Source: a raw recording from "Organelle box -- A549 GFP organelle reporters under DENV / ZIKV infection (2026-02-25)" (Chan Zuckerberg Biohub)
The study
Live A549 human lung adenocarcinoma cells, each well carrying one GFP-tagged organelle marker, were imaged in 3D every 6 h on a spinning-disk confocal in two uninfected wells, a Dengue-virus well and a Zika-virus well. The collection allows organelles and cell shape to be compared across these conditions.

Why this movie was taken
It is one field of an uninfected control well (B5), one of 16 uninfected fields with this marker; nobody chose it for what it shows. Left panel: GFP-tagged GOLGA2, a Golgi marker, as a maximum projection that may not span the cells' whole depth, shown with gamma 0.7 and fixed contrast; the brightest parts can saturate. Only a minority of cells on this plate appear to carry the tag. Right panel: label-free phase of the same field, one plane, reconstructed from brightfield. Scale 0.352 µm per pixel. There are only 4 frames, at 0, 6, 12 and 18 h after the first, so cells can move, divide or detach unseen between frames. No correction for bleaching, drift or focus was added. Fields of one well may overlap.

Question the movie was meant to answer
Without added virus, what do the GOLGA2 signal and the cells' shape, number and position do over 18 h, as a baseline for the infected wells?

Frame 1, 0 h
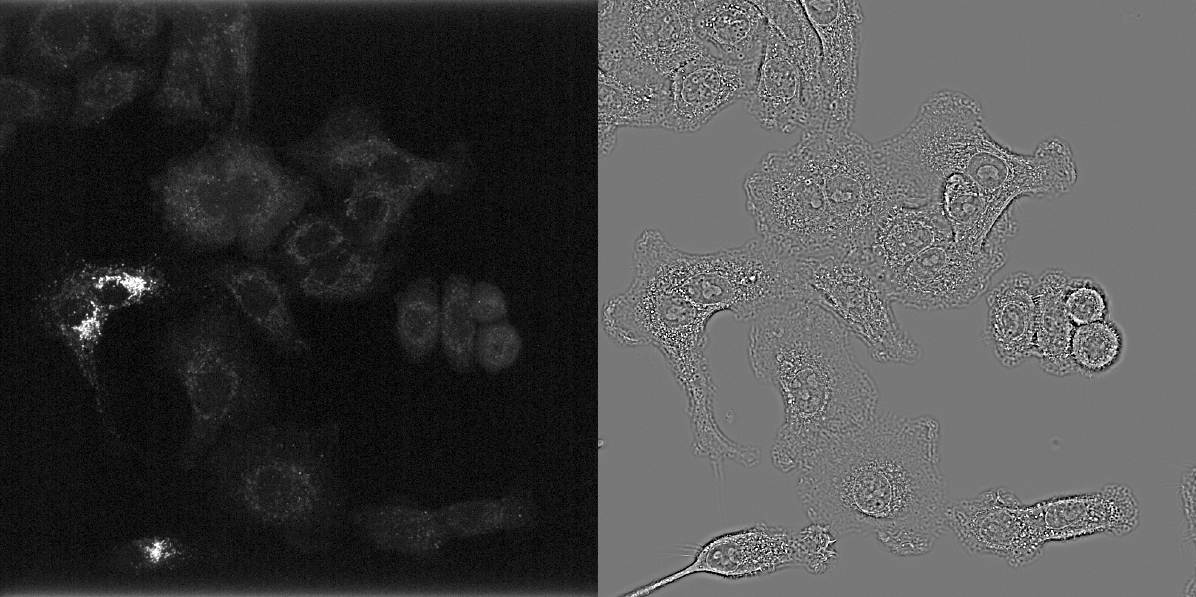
These are A549 lung carcinoma cells, growing sparsely enough to spread and crawl. GOLGA2 (GM130) is a matrix protein on the cis face of the Golgi, where cargo arrives from the ER. From other work, it helps tether incoming vesicles and link stacks into a ribbon, which microtubules gather near the centrosome and which disperses during mitosis. Dengue and Zika viruses replicate on ER membranes and mature through the Golgi, so this uninfected field shows how much Golgi form and cell behaviour vary without added virus.

Three Golgi complexes carry strong tag. Two lie against neighbouring nuclei in a branched cell mass, probably two adjoining cells, perhaps sisters, although one binucleate cell is possible. Each is a dense juxtanuclear cluster, with GOLGA2 puncta scattered into the long process; these may be outlying Golgi elements or transport intermediates, or partly a product of tag expression. The third is compact, in an elongated cell with a thin tail and a ruffled opposite end, a shape suggesting migration. The other cells show only faint haze and specks, probably autofluorescence or very low tag, so their Golgi cannot be judged. Most are flat with broad lamellae, but two in a small cluster are rounded: dividing, newly divided or poorly attached, which one frame cannot decide.

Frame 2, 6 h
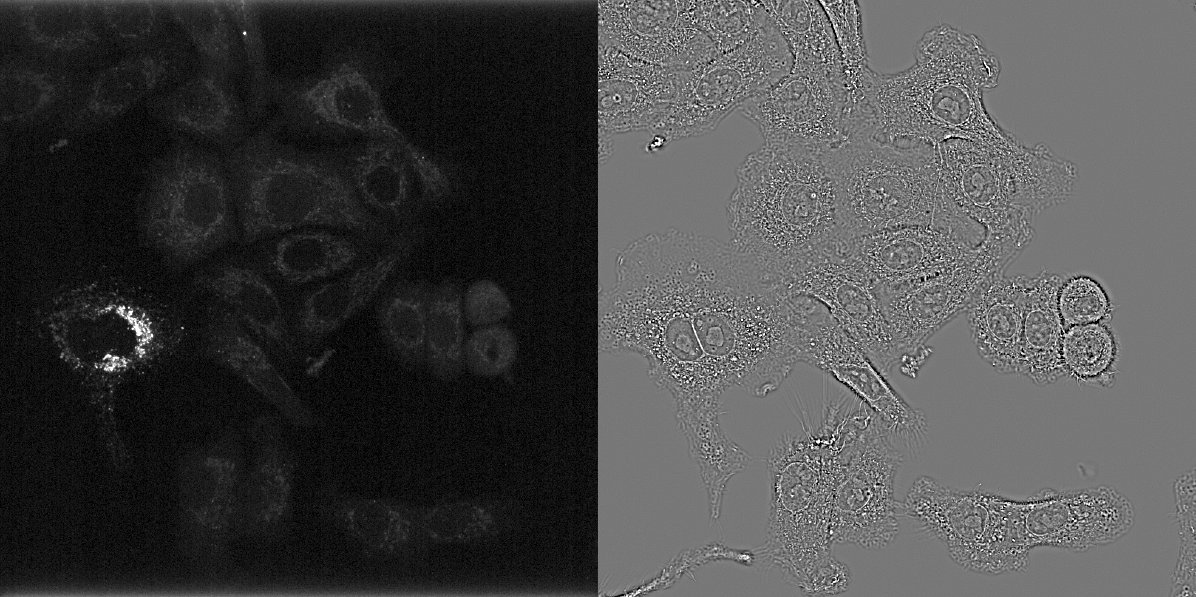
The two strongly tagged Golgi complexes have reorganised into one interrupted arc around a pair of closely apposed nuclei, heaviest on one flank, with puncta spreading into the surrounding cytoplasm. GOLGA2 is not concentrated between the nuclei, and the phase shows one broad lamella around both, so the earlier preference for two adjoining cells now looks weaker than a single binucleate cell. Microtubules probably gather the Golgi around the shared nuclear pair. Both nuclei are intact, so the scatter is not mitotic dispersal.

The third tagged Golgi has left view; only a thin process remains near its former place, probably because that cell crawled out, though detachment is possible. Elsewhere, the large central two-nucleus mass has resolved into two adjacent cells, and the lower cells have rearranged into a side-by-side pair; division or migration could explain this. The two rounded cells remain rounded, making one prolonged normal mitosis unlikely and weak attachment more plausible, although unseen divisions cannot be excluded.

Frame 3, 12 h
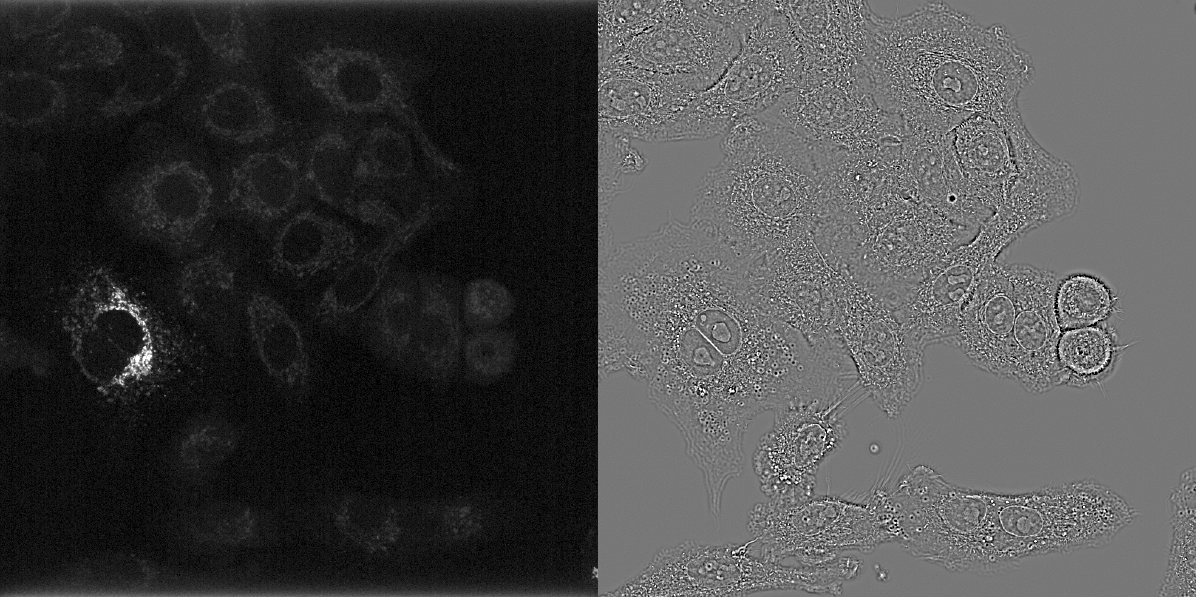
The binucleate cell has kept its long process but broadened it into a triangular tail: the tip lies where it was, still about 60 µm from the nuclei, so the cell has filled in behind a fixed end and has not reeled it in. Its two nuclei stay tightly paired, although the pair has turned within the cell. GOLGA2 again wraps the outside of the pair, now as a more continuous rim with its largest mass still on one flank, puncta fanning into the cytoplasm and a faint thread in the cleft between the nuclei. Both nuclei still share one Golgi and one lamella, which strengthens the single-cell reading. The outer tail has lost its scattered GOLGA2 although the tail itself remains; those elements may have travelled back along microtubules, dispersed or turned over.

A second strongly tagged Golgi appears at the field edge, partly cut off, so tagged cells do cross the boundary. Untagged cells have moved and respread, packing the central group more closely. In the lower pair, one cell has contracted into a small, spiky-edged body, and the other has probably moved down to join the elongated mass. An untagged cell now occupies the site of the thin process attributed to the lost tagged cell, so that process may have been this cell's. The two rounded cells have not spread, further favouring poor attachment over mitosis.

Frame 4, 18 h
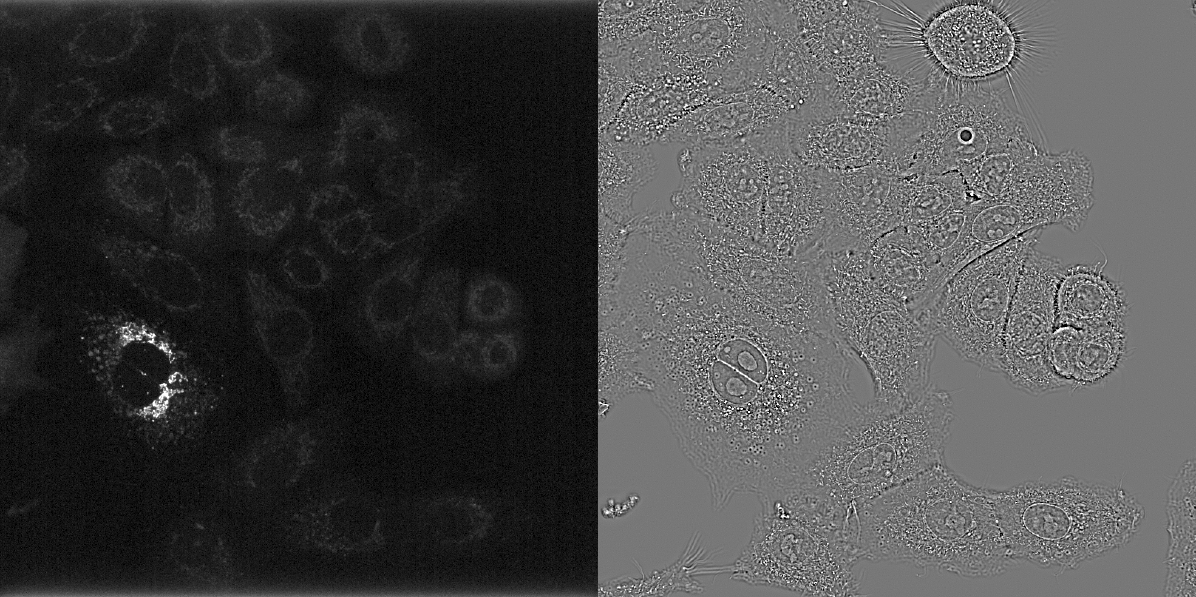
The binucleate cell has split its GOLGA2 rim into two dense masses, one beside each nucleus, with a gap where the continuous arc ran; the faint thread in the cleft now includes a brighter streak. The nuclei remain intact and paired within one broad lamella, with clear nucleoli, so this is not mitotic dispersal. Microtubules may be drawing the ribbon toward separate organising sites. In RPE1 cells the ribbon spreads around the nucleus in S and G2, then gathers into two complexes shortly before the nuclear envelope breaks down (PMC7290758), so cell-cycle stage is another possible cause. Rounder, dimmer GOLGA2 bodies on the opposite flank may be swollen Golgi or endolysosomal structures. The nuclear pair has moved about 15 µm, toward the tail, which has merged into the lamella and left a short spike at the old tip.

An untagged cell at the upper edge has rounded, anchored by radiating retraction fibres, probably for mitosis; its haze leaves an elongated central gap that could be chromosomes or a nucleus. Farther left, one nucleus's former place holds an apposed pair, and another small adjoining pair lies in the central group, suggesting unseen divisions or neighbours' arrival. The spiky cell has probably respread, so its contraction was reversible. The long-rounded pair now look flatter, with the lower one subdivided; division or one cell enclosing another could explain that, so poor attachment alone no longer suffices.

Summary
In interphase cells, microtubules and matrix proteins such as GOLGA2 are known to gather Golgi stacks beside the nucleus. Here, most of the evidence for this comes from one strongly tagged, probably binucleate cell. At 0 h it held two dense Golgi clusters, one beside each nucleus, with puncta extending into a long process. By 6 h the nuclei lay tightly together and GOLGA2 formed an interrupted arc around the pair. By 12 h the arc was more continuous, and the process had widened from a fixed tip and lost its outer puncta. At 18 h two dense masses stood apart again, although both nuclei remained intact, and the cell body had moved toward that tip. Total tag signal in the cell stayed within about 15%, apart from saturated pixels, so the Golgi was mainly redistributed, without visible mitosis. A second bright cell had left its site by 6 h, and another tagged Golgi showed briefly at the field edge at 12 h. The untagged cells crawled, respread and packed together. One cell contracted at 12 h and had probably respread by 18 h; another had rounded up by 18 h, possibly for mitosis.

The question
The movie answers this partly. Without added virus, GOLGA2 stayed juxtanuclear in the one bright cell that could be followed, but it changed from two clusters (0 h) to an arc (6 and 12 h) and back to two masses (18 h), with scattered puncta throughout. Splitting or scatter alone would therefore not show infection. Across all frames, most cells stayed attached and spread while changing shape and neighbours. Recognisable nuclei rise from about 24 to about 30, but unseen divisions, overlap and traffic across the field edges prevent a reliable cell count. One probably abnormal cell cannot define normal Golgi form: in three other uninfected fields, the strongly tagged Golgi were mostly compact. The faint cells add almost nothing about it.

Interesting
First, two nuclei that already adjoined at 0 h, with centres about 14 µm apart, pressed together from 6 h (12 µm, then 10 µm by 18 h) inside one lamella, sharing a Golgi. This could follow failed cytokinesis or cell fusion. I am fairly confident of binucleation, but not of its origin. A membrane marker, DNA dye and imaging every few minutes would test it.

Second, GOLGA2 separated into two masses by 18 h, with rounder, dimmer bodies nearby. Two organising sites may be pulling the ribbon apart, the cell may be moving through S or G2, when the ribbon spreads around the nucleus in RPE1 cells (PMC7290758), or tag expression may be disturbing it. The separation is clear; its cause is a guess. Centrosome, cell-cycle, microtubule and lysosome markers, plus endogenous GOLGA2 staining in untagged cells, would help.

Third, two neighbouring cells stayed round at 0, 6 and 12 h, then looked flatter at 18 h, the lower one subdivided by a crescent. This could be late division or one cell enclosing another, as in entosis, which can follow mitosis in adherent cancer lines (PMC5505699). My confidence in either is low. Membrane-labelled 3D imaging, with and without ROCK inhibition, could distinguish them.

